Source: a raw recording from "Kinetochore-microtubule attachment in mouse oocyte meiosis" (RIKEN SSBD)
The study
The authors ask how the stability of kinetochore-microtubule attachments is regulated in space and time during meiosis I in mouse oocytes, including the roles of Aurora B/C kinases, the phosphatase PP2A-B56 and Cdk1.

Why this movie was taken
It is one raw recording from a set connected with the Aurora B/C inhibitor AZD1152, and one of two recordings in its session, probably consecutive parts. The archive says the drug was added 3 h after nuclear envelope breakdown, but the frame of addition is not recorded. The set may include untreated controls, and whether this part includes any drug is unsure. Left: confocal maximum projection of 17 planes 1.5 µm apart; green is mEGFP-CENP-C (kinetochores), magenta is H2B-mCherry (chromosomes). Right: transmitted light, middle plane only. Field 30 µm, 0.119 µm per pixel; 42 frames about 5.07 min apart, 0 to 207.7 min. The stage at the first frame is not recorded. Fifteen frames are missing and black. Whole-field jumps are probably microscope re-centring. Depth is lost in the projection; images are smoothed, contrast is fixed per channel, bleaching is uncorrected, and microtubules are not labelled.

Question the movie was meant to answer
How do the chromosomes and kinetochore signals change in shape, arrangement, position and brightness over the recording?

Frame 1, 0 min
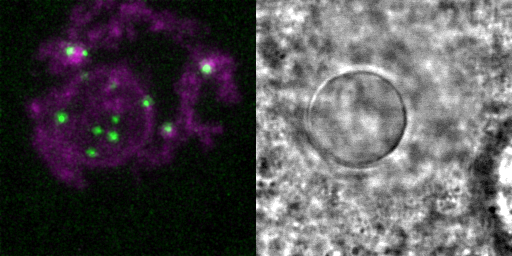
This is a mouse oocyte nucleus at the start of meiosis I. Its 20 bivalents, each a pair of homologous chromosomes joined by crossovers, must condense, attach to a spindle and biorient before the homologues separate. Microtubules bind at kinetochores, whose inner layer contains CENP-C. Aurora B/C phosphorylation weakens these attachments so that wrong ones can be released, while PP2A-B56 opposes it and Cdk1 activity rises through meiosis I. AZD1152 tests the Aurora B/C arm, though this part may contain no drug.

The oocyte still appears to be in the germinal vesicle state, in prophase I and before, or very close to, nuclear envelope breakdown. The nucleolus is intact, a smooth sphere about 11 to 12 µm across in transmitted light. H2B-marked chromatin forms a diffuse shell around it and loose strands extending away, with no separate condensed bivalents. CENP-C resolves into about a dozen spots, fewer than the 40 sister-kinetochore pairs expected, so several centromeres probably share each cluster. Some spots sit in dense H2B patches, probably pericentromeric heterochromatin; those over the nucleolus probably lie on its surface, flattened onto it by projection. The nuclear envelope itself is not clearly visible, and a drug given 3 h after breakdown should not yet be acting.

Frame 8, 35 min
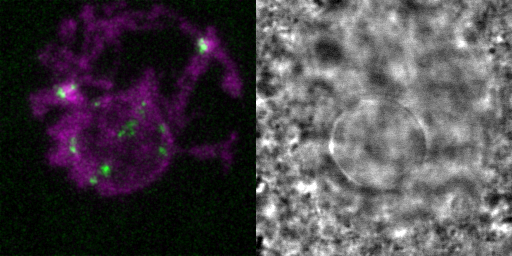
The nuclear envelope has probably broken down, or become freely permeable, between 25 and 35 min. Unbound CENP-C signal in the gaps between chromosomes was higher than in the cytoplasm through 25 min, and by 35 min it lies below it. Rising Cdk1 activity would drive this. The nucleolus survives for the moment, still about 11 µm across, but its edge is much fainter, probably because disassembly has begun, although a focus shift could add. In other mouse oocyte work the nucleolus with its chromatin coat also stays recognisable for some time after the envelope disintegrates (PMC11503394).

Centromeres that shared clusters are coming apart, probably because chromosome condensation has begun. CENP-C stays in about a dozen compact spots through 25 min, then by 35 min resolves into about 16 dimmer foci whose summed signal has hardly changed, as expected if each spot held several centromeres. The spots in the two dense H2B patches outside the nucleolus look subdivided, and an irregular chain of foci lies over the nucleolus. Some may be sister kinetochores or homologues, which the projection cannot tell apart, and rotation could expose a few overlapping spots. H2B strands remain joined and widely spread, with no separate bivalents.

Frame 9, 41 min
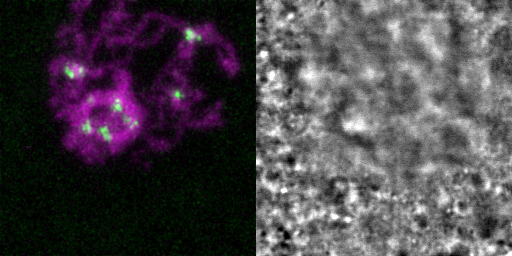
The nucleolus has come apart within about 5 min, soon after the envelope opened, and the chromatin that coated it is falling inward, as expected when rising Cdk1 activity dissolves nucleoli. The sphere is gone from transmitted light. A focus shift alone cannot explain this, because the H2B shell in the projection also shrinks, from about 14 to 9 µm across, around a smaller dark centre. The fainter edge at 35 min was therefore probably early disassembly. H2B looks brighter in the shell, mainly because the same chromatin now fills less space.

The centromeres on the shell moved inward with it, and their CENP-C foci now form a few tight groups around the ring. The two outlying clusters lie about 15 µm apart, against 17 µm at 35 min, but this distance already varied between 14 and 17 µm in the intact nucleus, so compaction across the whole nucleus is not yet shown. A faint CENP-C signal also begins to spread over the chromosome arms, about double its level at 35 min above background, perhaps because cytoplasmic CENP-C can now reach the chromatin. H2B strands remain spread, without separate bivalents. Granular cytoplasm still surrounds a smoother region, but that alone does not show an intact envelope.

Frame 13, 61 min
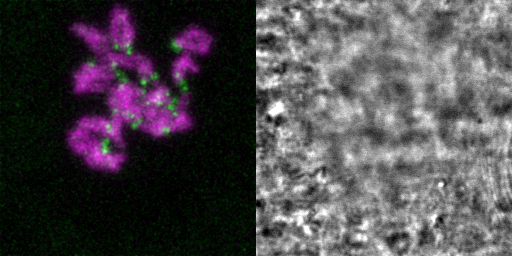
The bivalents are condensing into thick, separable bodies, the expected step after envelope breakdown as rising Cdk1 activity promotes condensin-driven compaction. By 46 min the H2B ring left by the nucleolus has lost its round outline, and the spread strands have drawn in, taking the chromatin's longest extent from about 23 to just under 20 µm. By 61 min it has lengthened again to about 22 µm as the strands become blunt, brighter lobes with dark gaps. Some lobes still touch or overlap, so 20 bivalents cannot be counted.

CENP-C briefly coats the chromosome arms: its signal there triples above background from 41 to 51 min, then falls by more than a third by 61 min while H2B goes on brightening, so it is not H2B signal leaking between channels. Extra CENP-C from the cytoplasm may bind chromatin loosely before being released, but this is a guess.

Centromere clusters break up too: CENP-C foci first string out in chains, about two dozen by 51 min, then scatter as about 30 dimmer dots. Their summed signal does not fall, so each dot is dimmer because fewer centromeres share it. Many sit at lobe ends facing the group's interior, fitting mouse chromosomes' terminal centromeres. Early microtubules may help arrange them, but this is a guess.

With breakdown at about 25 to 35 min, the 3 h drug addition would fall at about 205 to 215 min, around the end of this recording.

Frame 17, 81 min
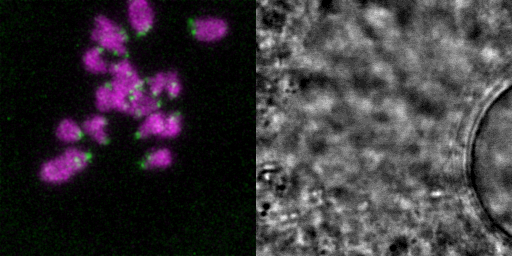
The bivalents are now separating and spreading outward, as expected in early prometaphase when microtubules push chromosomes apart. H2B bodies shorten into compact, rounded units with clear gaps: the hooked mass at the lower left opens by 66 min and resolves into discrete bodies by 81 min. The outermost bodies at opposite corners move from about 16 to 23 µm apart, while a central group stays overlapped, so 20 bivalents still cannot be counted.

CENP-C foci lie at the inward-facing ends of most outer bodies, with arms pointing out. In other mouse oocyte work microtubules first form an apolar, spherical spindle with chromosomes on its surface (PMC12457643), so this arrangement probably reflects its assembly, although microtubules are unlabelled. Pushing on the arms, perhaps by chromokinesins, could turn them outward, but that is a guess. The clearest bodies carry CENP-C at one end only, not at two opposite ends as in stretched, bioriented bivalents, so biorientation is not yet evident there. The diffuse CENP-C on the arms has fallen further from its 51 min peak, while the kinetochore foci keep their brightness.

The smooth refractile curve in transmitted light is probably an injection oil droplet, not a nucleolus.

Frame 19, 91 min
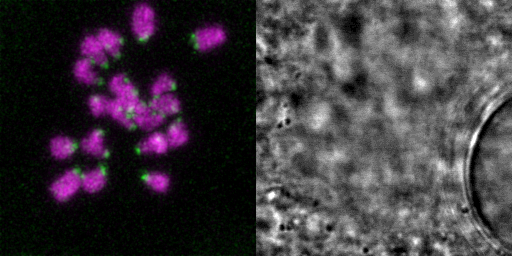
The bivalents keep individualising while the ensemble barely widens, so the main outward push seems to have slowed. The two outermost H2B bodies stay about 24 µm apart, but their neighbours part locally. The elongated body at the lower left divides into two compact bodies, with CENP-C foci on each at the end facing the group. They were probably two overlapping bivalents rather than one, a correction to the earlier impression of a single body there; homologue separation this early is unlikely. About a dozen bodies now lie outside the still-overlapped central group, compatible with 20 bivalents in all.

Most outer bodies keep their kinetochores inward, consistent with persistent microtubule pushing on the arms, though some at the right carry foci on outer or upper edges. The V-shaped body at the left has CENP-C at two tips about 2.5 µm apart, probably homologous kinetochores, with no clear stretching over 10 min. Stable biorientation is therefore still not evident.

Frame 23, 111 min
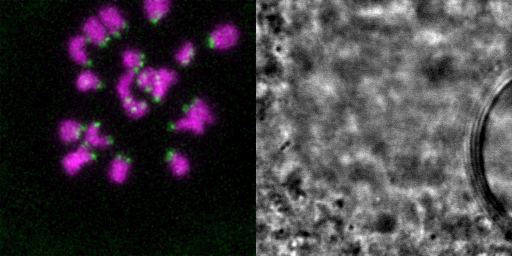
The remaining inner bivalents are being driven out of the crowded middle, while the outer boundary stays about 22 to 24 µm across. So the push noted earlier has slowed only at the periphery. The central H2B mass opens into a curved strip and a blunt cluster around a gap. Two flanking bodies pull clear by roughly 2 to 3 µm relative to their neighbours, and the right-hand pair moves outward but now overlaps.

The chromosome-poor space below the central cluster widens modestly, from about 5 to 6 µm, and some nine in ten outer CENP-C foci now lie on the inward side of their bodies. This fits chromosomes spread over a microtubule ball or early spindle, as in other mouse oocyte work. The central cluster, with foci superimposed on H2B, may lie above or below that structure.

The centromeres are now almost fully resolved: about 38 CENP-C foci can be separated, close to the 40 expected when each homologue of 20 bivalents carries one fused pair of sister kinetochores.

Biorientation is still not evident. The V-shaped body at the left has turned both CENP-C tips inward, still about 2.5 µm apart, and the lowest body carries two foci at one end, about 1 µm apart.

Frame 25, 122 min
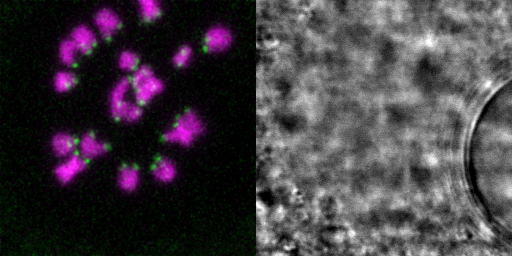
The bivalents are now shifting mainly around the edge of the group, not away from it: its greatest span grows by less than 1 µm, to about 23 µm between body centres. The small body at the left moves some 2 µm outward relative to its neighbours and joins an arc with three others, while the two lowest bodies draw together from about 7 to 4 µm apart. Sliding along the surface of a microtubule ball or early spindle would explain this, and may be a step toward the ring-like chromosome belt seen in other mouse oocytes, but that is a guess. The central cluster narrows and turns, with many CENP-C foci now along the gap beside the curved strip.

Kinetochores still mostly face inward. The right-hand of the two lowest bodies now shows two foci about 1 µm apart on its inward side, probably revealed by turning. The V-shaped body's tips remain about 2.3 µm apart, so there is still no clear stretching of the kind biorientation would produce.

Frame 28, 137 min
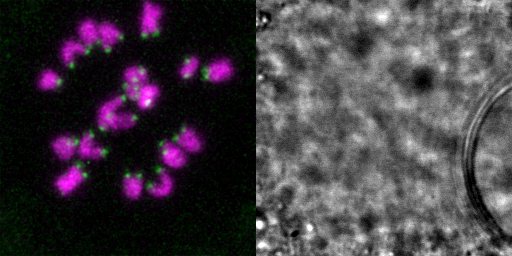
The bivalents are turning and redistributing without spreading further, as expected if they ride on a microtubule mass that has yet to pull homologues apart. Their greatest span stays about 22 to 23 µm. The overlapped right-hand pair separates by 127 min, and by 137 min each body shows two CENP-C foci facing inward. With these resolved, I count about 14 outer bodies, leaving some six for the central group if all 20 bivalents are in view.

The lower right body turns gradually into a hook with CENP-C at both tips, about 2.3 µm apart. Like the lowest and top bodies, it points both foci inward, so these are probably homologous kinetochores facing the same structure. That arrangement argues against biorientation, although attachment itself is not visible.

The centre is being reorganised: the curved strip opens into a V and backs away from the cluster by about 1 µm, while the small upper body joins that cluster. CENP-C foci scattered across its H2B suggest bivalents seen end-on, above or below the presumed microtubule mass.

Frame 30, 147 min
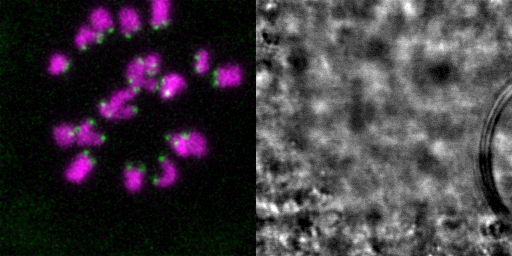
The crowded central bivalents are separating locally, while the outer set mostly keeps its arrangement, about 21 to 22 µm across. The brightest H2B body moves some 1.3 µm farther from its central neighbours, and the rest resolve into an elongated body, a compact one and a dim link. If the V holds two bivalents, the centre accounts for five or six, which fits the earlier estimate of 20 in all. Continued sliding or pushing over the presumed microtubule mass would explain this, although turning can also uncover overlapped bodies.

The V's gap narrows as its upper arm straightens. That arm and the neighbouring elongated body both carry CENP-C foci near opposite ends, possibly early candidates for biorientation. However, the foci stay about 4.2 to 4.4 µm apart along the arm, so tension is not evident, and overlap could create the arrangement.

Most outer bivalents still point both kinetochores inward. At the top, two neighbours part by nearly 1 µm, while the right-hand pair overlaps again, so rearrangement continues without ordered alignment.

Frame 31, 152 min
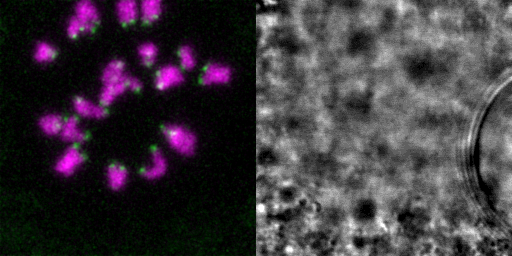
The central bivalents are still being pulled or pushed apart, and the V probably held two, as suggested earlier. Its lower arm breaks free and shifts about 2 µm outward relative to its surroundings, while the upper arm now merges with the neighbouring elongated body. Homologue separation is unlikely, because the freed body has CENP-C at both ends and the other bivalents remain intact. The small upper body and the brightest body also move about 1 µm away from the cluster. With the right-hand pair now almost fully overlapped, about 20 bivalents remain plausible.

The outer set barely widens, but the chromosome-poor space grows from about 7.5 to 8.7 µm between the kinetochores on its flanks. That fits bivalents moving around a presumed microtubule mass, with most kinetochores still facing inward. The freed body is a candidate for biorientation, but its foci, about 3.3 µm apart, show no clear stretching. The upper arm's earlier candidacy can no longer be judged because of overlap.

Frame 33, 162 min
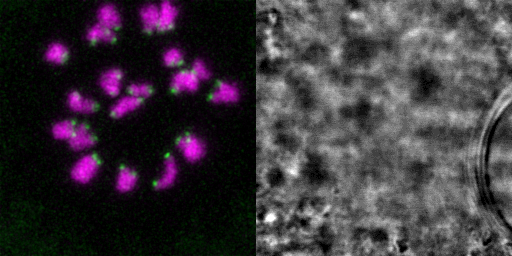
Several bivalents now lie with their kinetochores near opposite ends, and one gives the first sign of possible stretching. The lower right hook straightens into a shallow crescent, and its two CENP-C foci, tapering off the H2B ends, go from about 2.3 µm apart at 137 min to 2.9 and now 3.6 µm. Opposing pulls from microtubules would explain this and would be a step toward biorientation, although turning into the plane could mimic it.

The merged central cluster separates into three bivalents. The former "dim link" proves to be a small body with CENP-C at both ends, about 2.4 µm apart. The elongated one beside it is not visibly stretched, at about 3.6 µm, and the body freed by 152 min shortens from roughly 3.4 to 2.7 µm between foci, which argues against steady tension there.

I count about 19 bodies, and the lower right one, with three foci, may hide another. Most outer kinetochores still face inward, so alignment remains incomplete.

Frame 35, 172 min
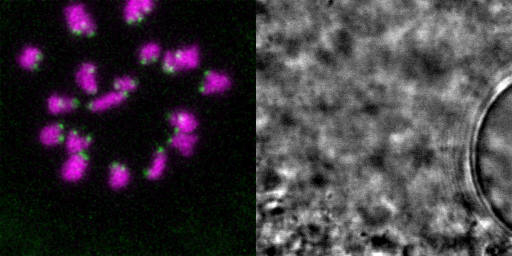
Some bivalents may be coming under tension, but not steadily. The elongated central one becomes straighter and thinner, and its CENP-C foci sit at the extreme ends, about 3.6 µm apart before and 4.4 µm now, as opposing microtubule pulls would produce. The lower right crescent, the earlier candidate, fills out and its foci draw back from about 3.6 to 3.2 µm, while those of the small central body go from about 2.4 to 1.9 µm. Tilting could explain some of this. Otherwise it fits short-lived pulls: other mouse oocyte work describes unstable attachments first and stable ones only after the spindle has become bipolar (PMC12214816), with Aurora B/C thought to help keep early ones weak.

The three-focus body at the right splits into two, each with its own CENP-C foci, confirming the suspected hidden bivalent and bringing my count to 20. The bivalents also turn together, by about 7° in 10 min, which carries the upper ones sideways relative to the lower ones without widening the set. They are probably held by one shared microtubule mass that rotates, although rotation of the whole oocyte would look the same. Most outer kinetochores still face inward, without ordered alignment.

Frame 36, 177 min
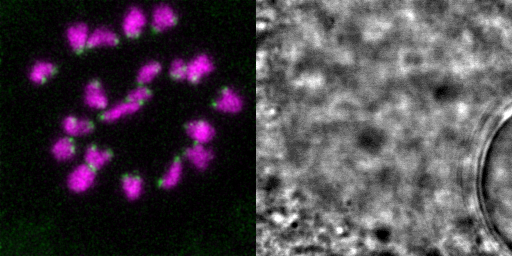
Three neighbouring central bivalents are turning toward a roughly shared axis, as they would if an elongating microtubule mass had begun to impose two opposite directions of pull. The upper one changes most: its two CENP-C foci lay side by side at one end, about 1.2 µm apart, and now sit at opposite ends, about 2.8 µm apart, as it swings down toward the other two. The elongated bivalent lengthens further, from about 4.3 to 4.8 µm between foci, which strengthens the case for tension there, while the small body recovers from about 1.9 to 2.5 µm. Tilting could contribute.

The lower right crescent holds at about 3.2 µm, and most outer kinetochores still face inward, so biorientation is only partial and probably unstable.

At the top, two H2B masses resolve into four bodies, each with CENP-C, giving 20 separately visible. They were probably overlapping bivalents, so the earlier count of 20 must have included unresolved ones; homologue separation would exceed that number.

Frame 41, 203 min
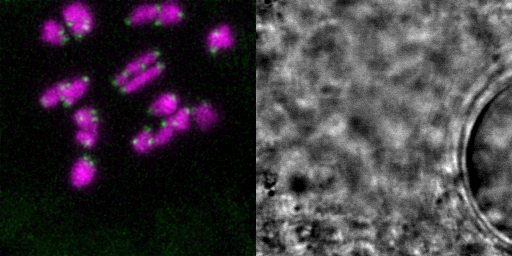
The presumed spindle now seems to have a clear axis, with more bivalents turned along it toward opposite sides. The inward-facing arrangement has broken up during the 26 min gap: nearly nine in ten outer CENP-C foci faced the middle of the group at 177 min, but only six to seven in ten do now. The central bivalents lie parallel, side by side, and the lower one is straight and narrow with CENP-C at both tips, about 5.1 µm apart. If it is the elongated bivalent that spanned 4.9 µm at 177 min, its tension has persisted. The upper one spans about 6 µm, but two more foci along its length suggest two bivalents overlapping end to end, so that length is not safe evidence of stretching.

Peripheral bivalents take up the same arrangement. One of the pair at the top probably carries its foci at opposite ends, about 4 µm apart and within some 10° of the central axis; those in the left pair tilt roughly along it, and an oval one beside the centre has foci about 3.2 µm apart. The lowest bivalent still faces both kinetochores inward, and the set stays about 22 µm across, so there is no metaphase plate.

I separate about 18 bodies; others may overlap or lie beyond the upper field edge. Identities across the gap are uncertain. With breakdown at about 25 to 35 min, this is just before the stated time of drug addition.

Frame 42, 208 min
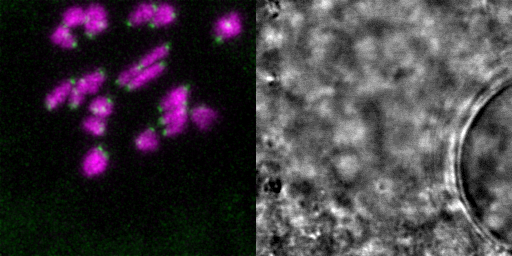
Spindle forces probably keep sorting the bivalents along the shared axis, while the lower central bivalent holds about 5 µm between its CENP-C foci in both frames, as persistent tension would allow. Its upper neighbour is probably two bivalents, as suspected: its inner foci come together from about 2.3 to under 0.5 µm while its tips part from about 6 to 7 µm, as expected if two overlapping bivalents slide end to end. Homologue separation is unlikely this early.

The left pair also parts, revealing a straight bivalent with CENP-C at both ends, about 4 µm apart. The stretched member of the top pair swings by about 10° into line with the central ones. The group beside the centre packs together, its foci now on opposite sides, some 4 µm apart and within about 20° of the same axis. Biorientation therefore seems to be starting in central and peripheral bivalents alike, although attachments themselves are not visible.

The lowest bivalent still faces both kinetochores inward, the set stays about 22 µm across, and no metaphase plate forms. Three bodies at the top left bring my count to about 18 to 20. The recording thus ends in prometaphase I, about 173 to 183 min after breakdown, close to the stated time of drug addition, so a drug effect should not yet be expected.

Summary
In mouse oocyte meiosis I, 20 bivalents must condense and attach to a self-organising spindle, with homologous kinetochores pulled toward opposite poles. At 0 min the nucleolus was intact, chromatin was diffuse and CENP-C marked about a dozen centromere clusters. Between 25 and 35 min unbound CENP-C signal between the chromosomes fell from above to below the cytoplasmic level, so the envelope probably broke down then, although it was not seen directly. The clusters began to come apart by 35 min, and the nucleolus disappeared between 35 and 41 min as its chromatin shell fell inward. CENP-C then coated the chromosome arms, strongest at about 51 min among the visible frames. By 61 to 81 min the bivalents had become compact bodies and spread to about 23 µm, most outer ones with kinetochores inward, probably pushed by a central microtubule mass. From 91 to 152 min they rearranged around it while the central group loosened. From 162 min some bivalents stretched, at first unsteadily. By 203 to 208 min central and some peripheral ones lay along a shared axis, as expected from an elongating spindle. No metaphase plate or homologue separation appeared.

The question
Largely, within the limits of a projection. Chromatin changed from diffuse strands (0 min) to compact, brighter bodies (81 min), then some elongated bivalents (208 min). They spread to about 22 to 23 µm and then mainly rearranged (137, 162 min), once turning together by about 7° (162 to 172 min). CENP-C changed from 12 bright clusters to about 30 dimmer foci by 61 min and 38 to 40 from 111 min, close to the 40 expected. The dimming up to 61 min is explained by sharing among more foci, since their summed signal did not fall, and the typical focus then kept its brightness to 208 min, so bleaching was probably small. Diffuse CENP-C on the arms, in contrast, fell steadily after 51 min. About nine in ten outer foci faced inward from 111 to 177 min, but only six to seven in ten at 203 to 208 min. Projection, overlap and missing frames, especially between 177 and 203 min, limit counts, distances and identities. Attachment stability is not shown, and 3 h after breakdown falls at about 205 to 215 min, so an AZD1152 effect cannot be assessed.

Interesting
1. Kinetochores switch from facing inward to lying along a shared axis between 177 and 203 min. The change is clear, but the frames in between are missing. In other mouse oocyte work bivalents moving to the inner region of the spindle equator stretch earlier than outer ones (PMC12457643). Here the order is not that simple: the peripheral lower right crescent was among the first to stretch (162 min), while the lowest bivalent still faced inward at 208 min. Three-dimensional kinetochore tracking with labelled microtubules and poles would test where stretching starts.

2. Kinetochore separation fluctuates. The lower right crescent goes from about 2.2 µm (137 min) to 3.7 (162) and 3.2 (172); a small central bivalent goes from 2.3 to 1.9 to 2.6 µm (162 to 177 min). Attachments may form and release repeatedly, but tilting makes me only moderately confident. Faster three-dimensional imaging, with Aurora B/C inhibited before this stage, would test it.

3. CENP-C coats the chromosome arms after envelope breakdown, then leaves over the next two and a half hours while the kinetochore foci stay bright. A sister oocyte shows the same order: loss of the nuclear pool, disappearance of the nucleolus, then coating. The pattern is clear; cytoplasmic CENP-C binding loosely to chromatin is a guess and could depend on overexpression. Endogenously tagged CENP-C, with photobleaching of the arm pool, would test it.

4. Chromatin collapses inward as the nucleolus dissolves (35 to 46 min), which might gather centromeres before spindle assembly. The collapse is clear; its function is speculative, and mouse oocytes are reported not to form the compact chromosome cluster seen in human and pig oocytes (PMC10014578). Removing the nucleolus beforehand would test whether later arrangement depends on it.

